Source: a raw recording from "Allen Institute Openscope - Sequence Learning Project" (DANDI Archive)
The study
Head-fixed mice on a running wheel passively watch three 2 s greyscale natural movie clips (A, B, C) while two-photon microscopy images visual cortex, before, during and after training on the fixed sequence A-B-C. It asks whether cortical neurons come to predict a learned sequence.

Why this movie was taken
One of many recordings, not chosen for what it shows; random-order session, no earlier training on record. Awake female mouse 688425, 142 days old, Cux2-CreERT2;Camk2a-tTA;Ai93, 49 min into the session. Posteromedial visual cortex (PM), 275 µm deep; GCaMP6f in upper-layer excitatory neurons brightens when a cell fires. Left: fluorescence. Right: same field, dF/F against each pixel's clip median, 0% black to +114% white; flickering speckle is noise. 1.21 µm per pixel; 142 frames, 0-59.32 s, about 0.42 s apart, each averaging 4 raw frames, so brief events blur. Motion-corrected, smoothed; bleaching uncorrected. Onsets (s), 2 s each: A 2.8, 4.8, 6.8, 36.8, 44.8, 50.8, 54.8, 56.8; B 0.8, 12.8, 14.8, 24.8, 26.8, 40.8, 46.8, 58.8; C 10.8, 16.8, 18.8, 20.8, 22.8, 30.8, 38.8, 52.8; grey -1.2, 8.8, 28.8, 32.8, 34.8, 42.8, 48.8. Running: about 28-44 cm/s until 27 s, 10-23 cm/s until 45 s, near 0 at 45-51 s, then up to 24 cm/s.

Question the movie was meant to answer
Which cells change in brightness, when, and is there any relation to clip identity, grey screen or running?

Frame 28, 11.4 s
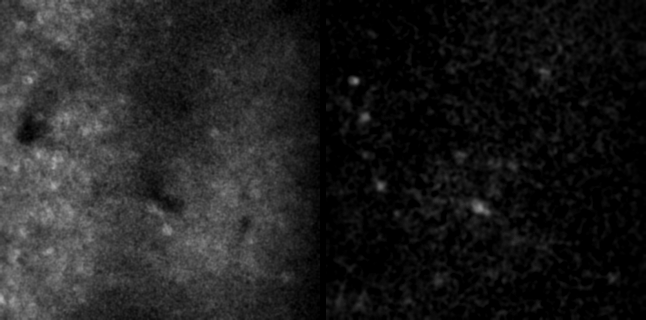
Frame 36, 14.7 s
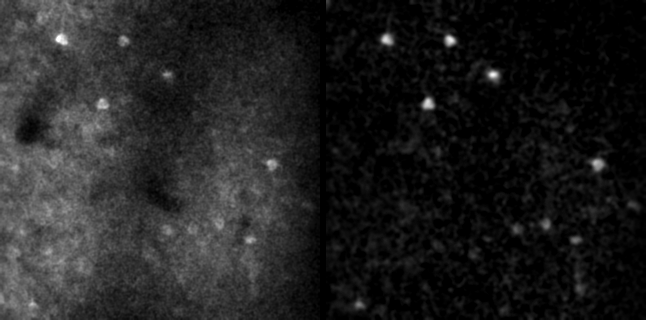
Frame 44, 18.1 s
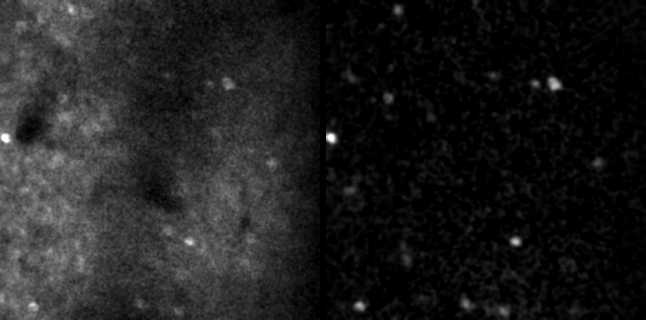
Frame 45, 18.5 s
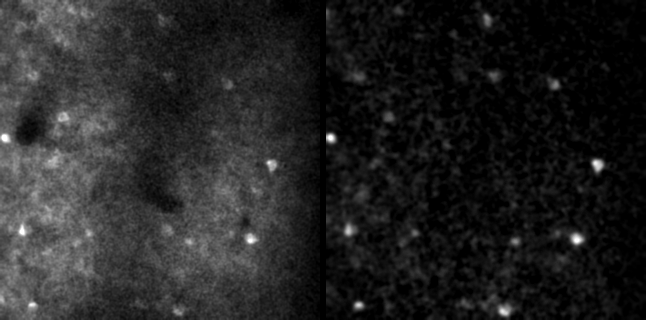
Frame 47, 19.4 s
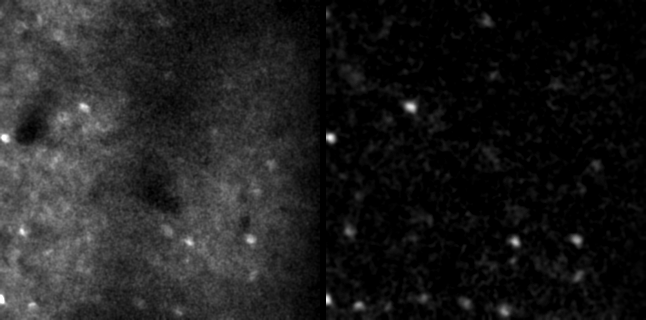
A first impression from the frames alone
One neuron marks a late moment of clip C across running speeds and preceding stimuli. Frames: this soma is bright late in C at 11.8, 18.1-18.5, 23.6, 40.4 s and other C trials. The notes measured a peak 1.4-1.7 s into seven of eight C clips, near-silence in A, B and grey apart from carry-over, and label shuffles matching this in fewer than 1 in 1000 draws. C followed grey, A, B or C, at fast and slow running. Inference: a late-C feature drives the cell. The exception, about 0.6 s into the C at 18.8 s, came straight after it fired at 18.5 s, so it may be carry-over, early re-firing, or a shift with repetition. Such a reliable cell, before training, is a useful baseline for asking whether learning moves its firing earlier.

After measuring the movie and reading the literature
A neuron tuned to one film clip's end
In one minute of imaging, one visual-cortex cell fired near the end of seven of eight showings of one short film clip while the mouse ran, but what is probably the same cell did so in only one of ten showings three days later, when the mouse sat still and the clips came in a fixed order.

What fails comes first. In the only other movie where the same cell could be sought, it answered 1 of 10 C clips. The whole session at full frame rate, C clips at rest before training, gaze and clip content could not be examined.

Within the 59 s excerpt, one neuron in the lower-left corner of this PM field does prefer late C. Its peak sample lies 1.4-1.7 s into C in 7 of 8 clips, and late events occur in 7 of 8 C clips against 2 of 21 others, one of those two being bleed from a soma below. Removing the run of consecutive C clips leaves 5 of 5 against 2 of 20. Permutation gives p=0.002 even against the best of 178 cells; circular shifts of the labels, which respect slow changes, rank the true order first of 29, p=0.034.

The first reading needs correcting. The cell bright at 11.8 s is a neighbour. One real event falls in B at 14.7 s. Crossing times spread from about 0.7 to 1.6 s, and the cell fires through much of C during the fast back-to-back stretch. All eight C clips fell during running, so rest was not tested.

Averaging four raw frames and sampling every 0.42 s blur timing and could make peaks look more alike than the spikes are; they cannot create a preference for C over A and B. The excerpt could flatter the cell, because eight clips are a small part of the session. Image shifts stayed under a third of a pixel.

Three days later the same field is recognisable, with a small source at the expected spot. Noise was lower, and responses of even a quarter the earlier size should have been detected in 73% of clips, so the loss is real for that spot. One control cell, tuned to early A, persisted (6 of 8, then 7 of 9), but four of five other tuned cells gave no hits and the fifth 2 of 10. A plane change, a mismatched cell or rest could explain it. Rest alone is doubtful, since a stationary mouse in another movie has 12 of 36 clip-locked cells.

Such cells are ordinary: 4 of 5 distinct fields have some, from 3 of 166 to 21 of 46; one has none of 12. The nearest paper I opened, PMC8397750, already describes brief, well-timed movie episodes with unstable gain in V1, and PMC8397766 describes peaks that vanish between sessions. What remains is one more example in PM.

Seen: clip and phase preference in one cell for one minute. Inferred: visual drive by late-C content. Untested: the feature, gaze, state and learning.

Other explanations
Chance or selection of the best cell: p=0.002 field-wide, circular shift only p=0.034; about 4%.
Bleed, motion, projection: compact fixed footprint, shift at most 0.25 px; about 2%.
Running as the driver: silent in A at 2.8-8.8 s and grey at similar fast speeds; about 3%. Running as a permissive gain for the training-day loss: about 35%. Against it, the stationary mouse of rec_16014990 has 12 of 36 cells clip-locked and the A-early cell stays locked at rest, so rest does not abolish such tuning in general.
Gaze or arousal locked to late C: untestable; about 10%.
Generic clip-end anticipation: ends of A and B do not drive it apart from one B event; about 3%.
Training-day loss from plane change or a mismatched cell: about 45%; only 7 of 41 sampled main-movie positions were active.
Training-day loss from repetition, drift or learning: about 15%. Events at 42.5, 48.4, 54.7 s (A phase 1.6-1.8 s), others in B and one in C at 58.1 s: too few to read.
The 18.8 s exception: 0.37 rising to 0.43 in an already active cell; carry-over with re-firing fits, a repetition shift is not established.

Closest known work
Nearest: PMC8397750 (opened at passages): V1 L2/3 neurons answer natural movies in sparse, well-timed episodes (median 0.66 s), stable in time, unstable in gain over weeks. Same: a short episode at a fixed movie time whose strength differs between sessions. Differs: V1, GCaMP6s, weekly sessions. Left as new: only one further example, in PM with 2 s clips in random order; no new principle.
PMC8397766 (opened at passages): single response peaks to movies appear and disappear between V1 sessions, sometimes suddenly. Differs in area and interval; here state also changed.
PMC8967903 (opened at passages): running tuning is diverse in areas including PM, where activity often falls with speed. This does not favour a simple loss of gain at rest.
PMC9481246 (opened at passages): behavioural change explains a significant part of apparent drift in movie responses.
PMC10619982, PMC10849505 (abstracts only): movie-fields across mouse areas; V1 sequence learning.

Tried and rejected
A event at 4.2 s as a target response: footprint is another soma. B event at 14.7 s as bleed: footprint is on target, kept as an exception. Size or onset against speed: not significant, n=8. Field-wide late-C bias: mean late event activity 0.067 in C, 0.050 A, 0.044 B, 0.018 grey; untested differences. Bleed in the training movie: correlations with surrounding points -0.17 to 0.06. Low sensitivity in training: injection rejects it down to quarter size. My earlier wording 'three of four other cells fell silent' and '5 of 6 movies' was wrong or double-counted a field; replaced here by counts from checks.

